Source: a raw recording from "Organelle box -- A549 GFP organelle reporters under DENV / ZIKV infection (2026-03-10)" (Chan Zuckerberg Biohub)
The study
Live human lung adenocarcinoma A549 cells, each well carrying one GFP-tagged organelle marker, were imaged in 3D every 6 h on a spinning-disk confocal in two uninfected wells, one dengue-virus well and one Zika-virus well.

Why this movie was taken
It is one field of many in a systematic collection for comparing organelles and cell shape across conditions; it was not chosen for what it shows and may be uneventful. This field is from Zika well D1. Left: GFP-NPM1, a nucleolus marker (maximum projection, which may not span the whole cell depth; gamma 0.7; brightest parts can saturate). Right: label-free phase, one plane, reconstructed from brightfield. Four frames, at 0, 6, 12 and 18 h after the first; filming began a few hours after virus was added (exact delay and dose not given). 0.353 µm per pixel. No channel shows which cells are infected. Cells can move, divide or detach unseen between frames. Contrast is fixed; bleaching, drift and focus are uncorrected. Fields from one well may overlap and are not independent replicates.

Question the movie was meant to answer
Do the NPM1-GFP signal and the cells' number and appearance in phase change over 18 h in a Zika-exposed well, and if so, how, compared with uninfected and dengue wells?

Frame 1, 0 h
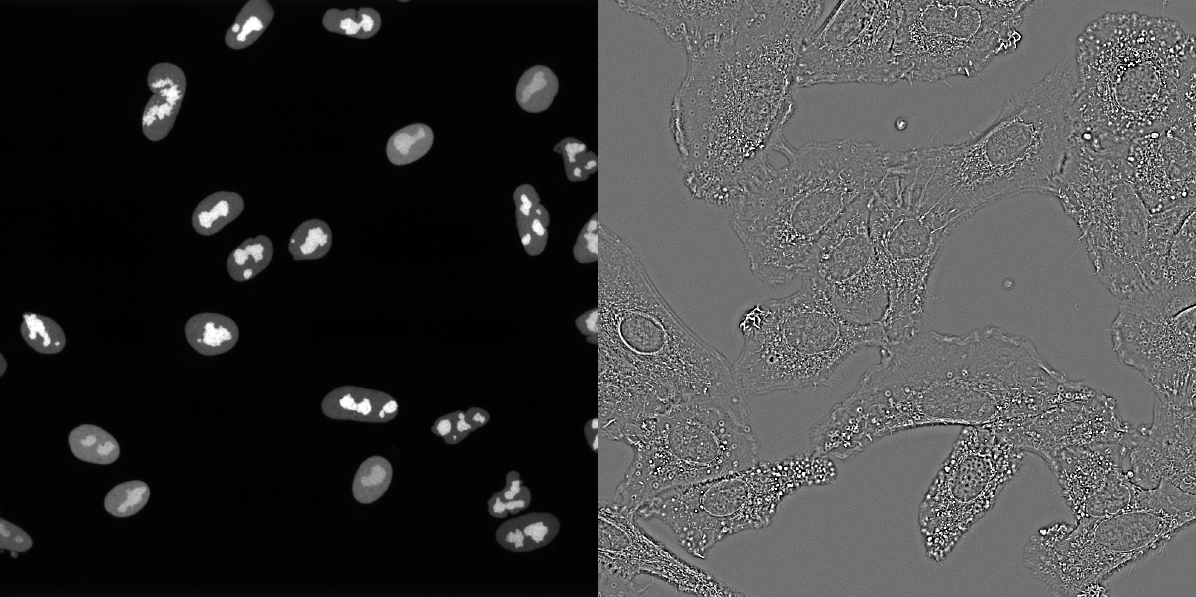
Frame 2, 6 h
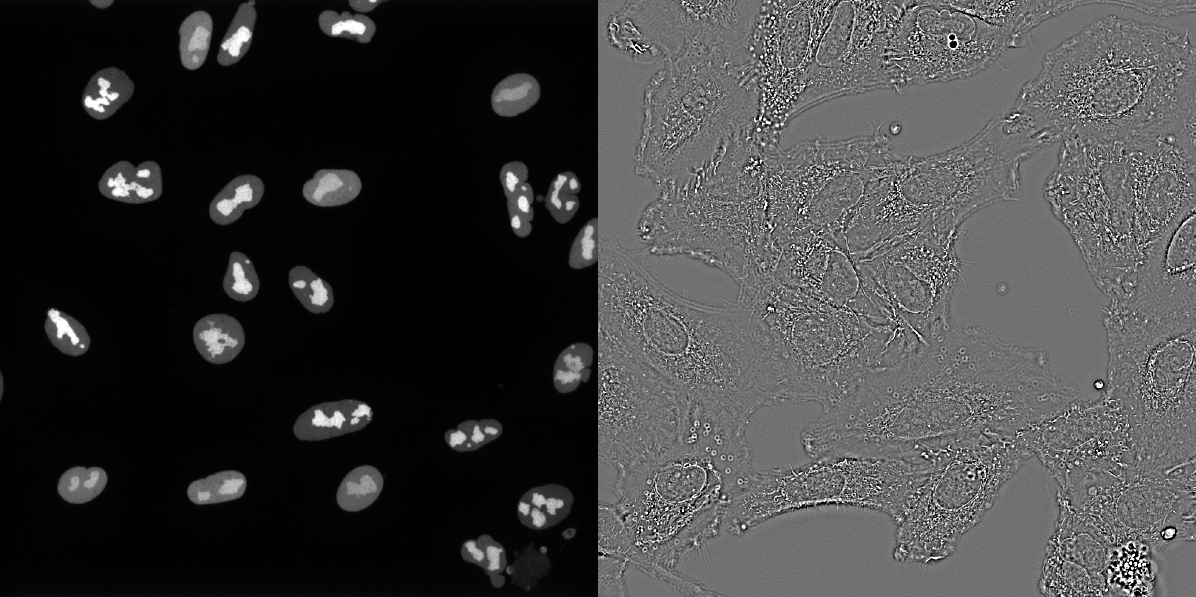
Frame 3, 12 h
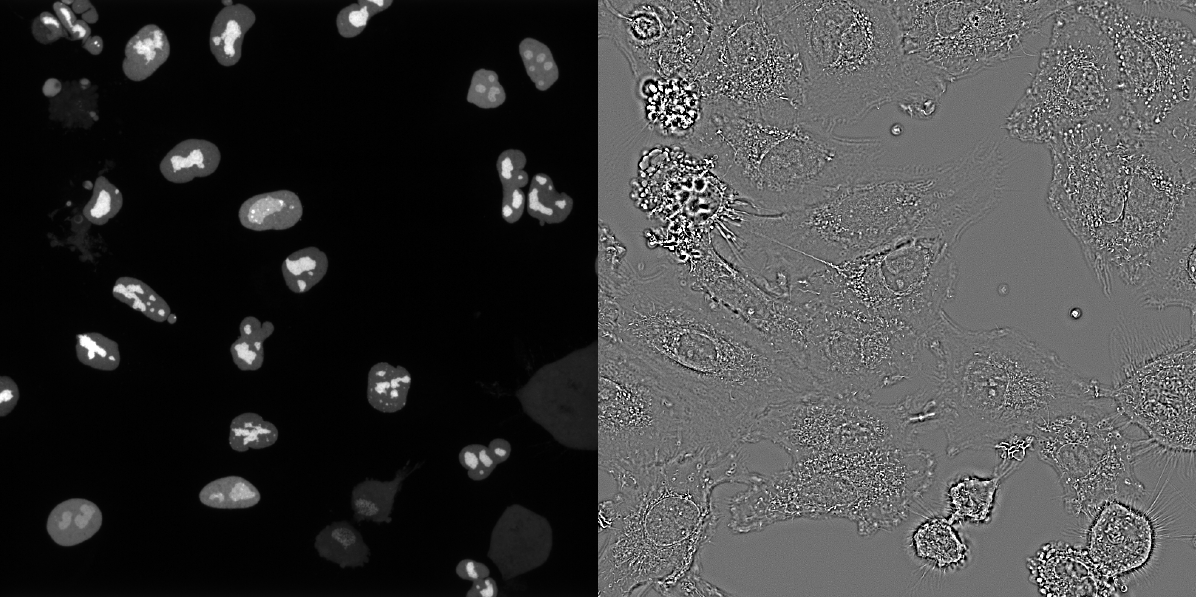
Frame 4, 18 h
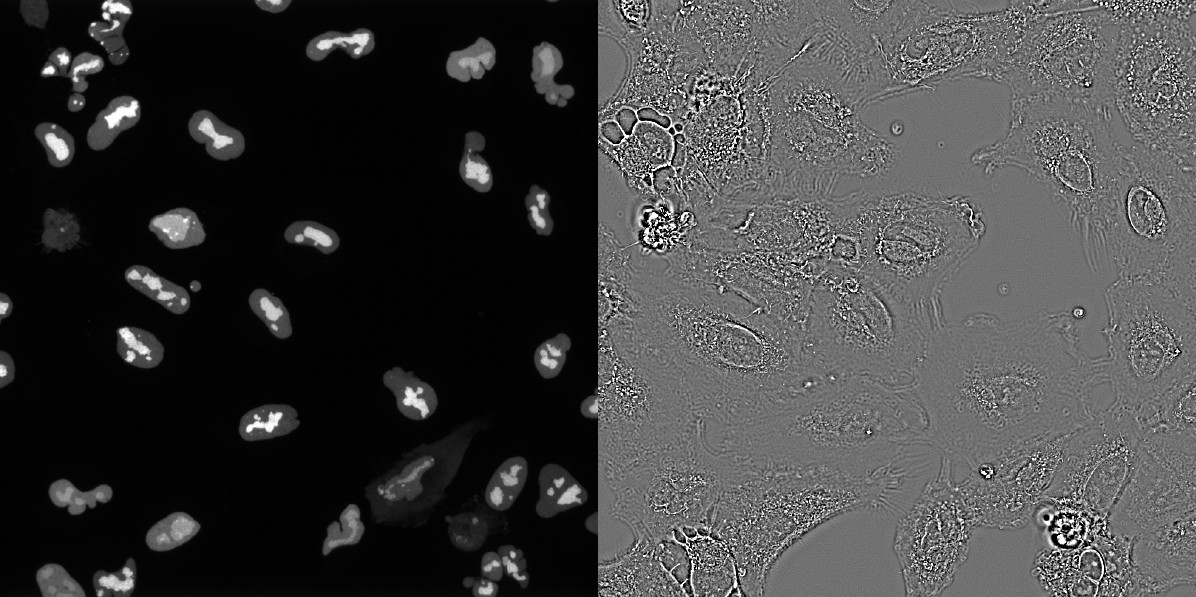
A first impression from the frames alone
Cells fill with large clear vacuoles while nucleoli stay bright. At 18 h two cells hold several large, phase-clear, sharply bounded vacuoles packed around nuclei whose NPM1 is still condensed in bright nucleoli. Earlier frames show none this large. Zika is known to swell the ER into vacuoles in some cells, and the notes record no such vacuoles in the uninfected or dengue fields. Massive cytoplasmic vacuolation with an intact nucleolus would mean cytoplasmic damage precedes nucleolar stress. Swollen endosomes, macropinosomes or unrelated stress remain possible.

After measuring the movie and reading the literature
Zika-well lung cells with large clear vacuoles
In two of three views of a Zika-exposed dish, four lung cells held large clear bubbles beside their nuclei at the last time point while their nucleoli looked normal, but the count is too small to blame the virus and the bubbles' origin is untested.

The missing tests come first. Nothing here shows which cells are infected, what the compartments are, or whether they lie inside one cell, and the one comparison that could be run, vacuolated cells in Zika against uninfected fields, was not significant (p 0.15; about 0.28 without the border-cut cell).

What is seen is solid but small. At 18 h two cells at the left of this field are ringed by smooth, dark, sharply walled compartments; four that segmented cleanly measured 3.3-7.0 µm. None this large was seen at 0 or 6 h. A second Zika field has two more cells with them at 18 h, one of which lacked them at 12 h. A third Zika field has no clear case. Two uninfected and one dengue field have none of the largest size, but one uninfected cell has a cluster of about 4-5 µm, overlapping the smaller Zika ones. Automated detectors did not separate the wells.

In 4 of 4 vacuolated cells NPM1 remained nucleolar, with ratios of 3.9-5.6, mostly above their field medians. That ratio also differs strongly between uninfected fields, so it shows retention, not health.

The upper cell's descent from the blebbed 12 h cell is not established: two 18 h nuclei fit. The claim that cytoplasmic damage precedes nucleolar stress therefore fails for want of order, lineage and any later nucleolar change.

Could the data format produce this? GFP is a maximum projection that may miss depth and can overlay nuclei of different cells; phase is one reconstructed plane whose halos may sharpen walls. Closed polygonal compartments beside normal-looking neighbours are unlikely to be made by reconstruction, but a single plane cannot separate vacuoles from fluid between overlapping or engulfed cells. In both main-movie cells a wall encloses nucleus and granular cytoplasm with the compartments outside it, which keeps that rival alive.

The leading explanation is the vacuolation already attributed to Zika, at about 45%. The nearest paper I opened reports it in neural progenitors and cites it in HeLa, fibroblasts and astrocytes; a review describes the vacuoles as ER-derived. The original report could not be opened. Swollen macropinosomes or endolysosomes (25%) and intercellular clefts (25%) remain serious. What is left as new is only the coexistence of vacuoles and nucleolar NPM1 in four A549 cells of unknown infection status.

The record has no paper and mentions no vacuoles. A blind count over all 16 Zika and 32 uninfected fields, with viral, ER and endosome markers and membrane data in 3D, would decide it.

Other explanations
1) Swollen macropinosomes or endolysosomes, whether or not caused by virus: about 25%. For: phase-clear walls; drug-induced methuosis is described in A549 (abstract of PMC9267113); a small cluster in an uninfected cell. Against: no 7 µm ones in 2 uninfected fields. Needs markers. 2) Fluid clefts between overlapping cells, or a cell in or on another (entosis-like): about 25%. For: in both main-movie cells a wall encloses nucleus plus granular cytoplasm with the compartments outside; a dimmer nucleus adjoins the lower one; dying cells are close to the upper one. Against: single nucleus in the upper cell and in ZIKV_10 cell B, with granular cytoplasm outside the ring. Needs 3D membrane data. 3) Phase-reconstruction artefact: about 5%. Halos may exaggerate the walls, but closed polygonal compartments next to normal-looking neighbours are unlikely to be made by it. 4) 'Cytoplasmic damage precedes nucleolar stress': not supported; no later nucleolar disruption was seen in these cells and order was not sampled.

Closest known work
Nearest opened: PMC9555206 (passages read): says massive vacuolation leading to paraptosis-like death was reported in Zika-infected HeLa, foreskin fibroblasts and astrocytes, and shows vacuoles in infected neural progenitors by EM. Same: large cytoplasmic vacuoles with Zika. Different: cell type, proven infection, no nucleolar marker in the passages read. PMC6971992 (review, passages read): ER-derived vacuoles by time-lapse and EM, then paraptosis-like death. Left as new: only NPM1 retention seen beside vacuoles in 4 A549 cells of unknown infection status. Original report PMC5470047 (Monel 2017): tried, not available, so whether it covers A549 or nucleoli is unknown to me. PMC13288479 (passages read): Zika and West Nile replication vesicles cluster beside the nucleus in A549, with UPR; no large-vacuole passage returned. PMC9431523 (passages read): Zika-infected A549 round up from about 24 h; no vacuole passage returned. PMC7697661, PMC8265652 and PMC9267113: abstracts only; vacuoles in infected neural progenitors, UPR in infected A549, and drug-induced methuosis in A549.

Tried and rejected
Strict detector: misses most vacuoles plain by eye (1 hit in main frame 4) and gives one hit in an uninfected field, so neither its zeros nor its hits compare wells. Loose detector: fires on dying cells and other structures (uninfected2_0 scored 708 and 606 px at 12 and 18 h, mainly from a rounded cell). Shuffled 54-tile review at 18 h: clear large vacuoles only in Zika tiles, the small cluster in an uninfected tile; I had already seen the movies, so not blind. Oval rings in an uninfected2_0 cell coincide with a nucleus. Denominators of 58 and 37 are segmented objects and include some touching nuclei and dying masses. Side lead: irregular objects (solidity below 0.93) at 18 h were 11/25, 5/14, 9/19 in Zika, 2/15 and 5/22 in uninfected, 4/18 in dengue fields; same contamination, not tested further.

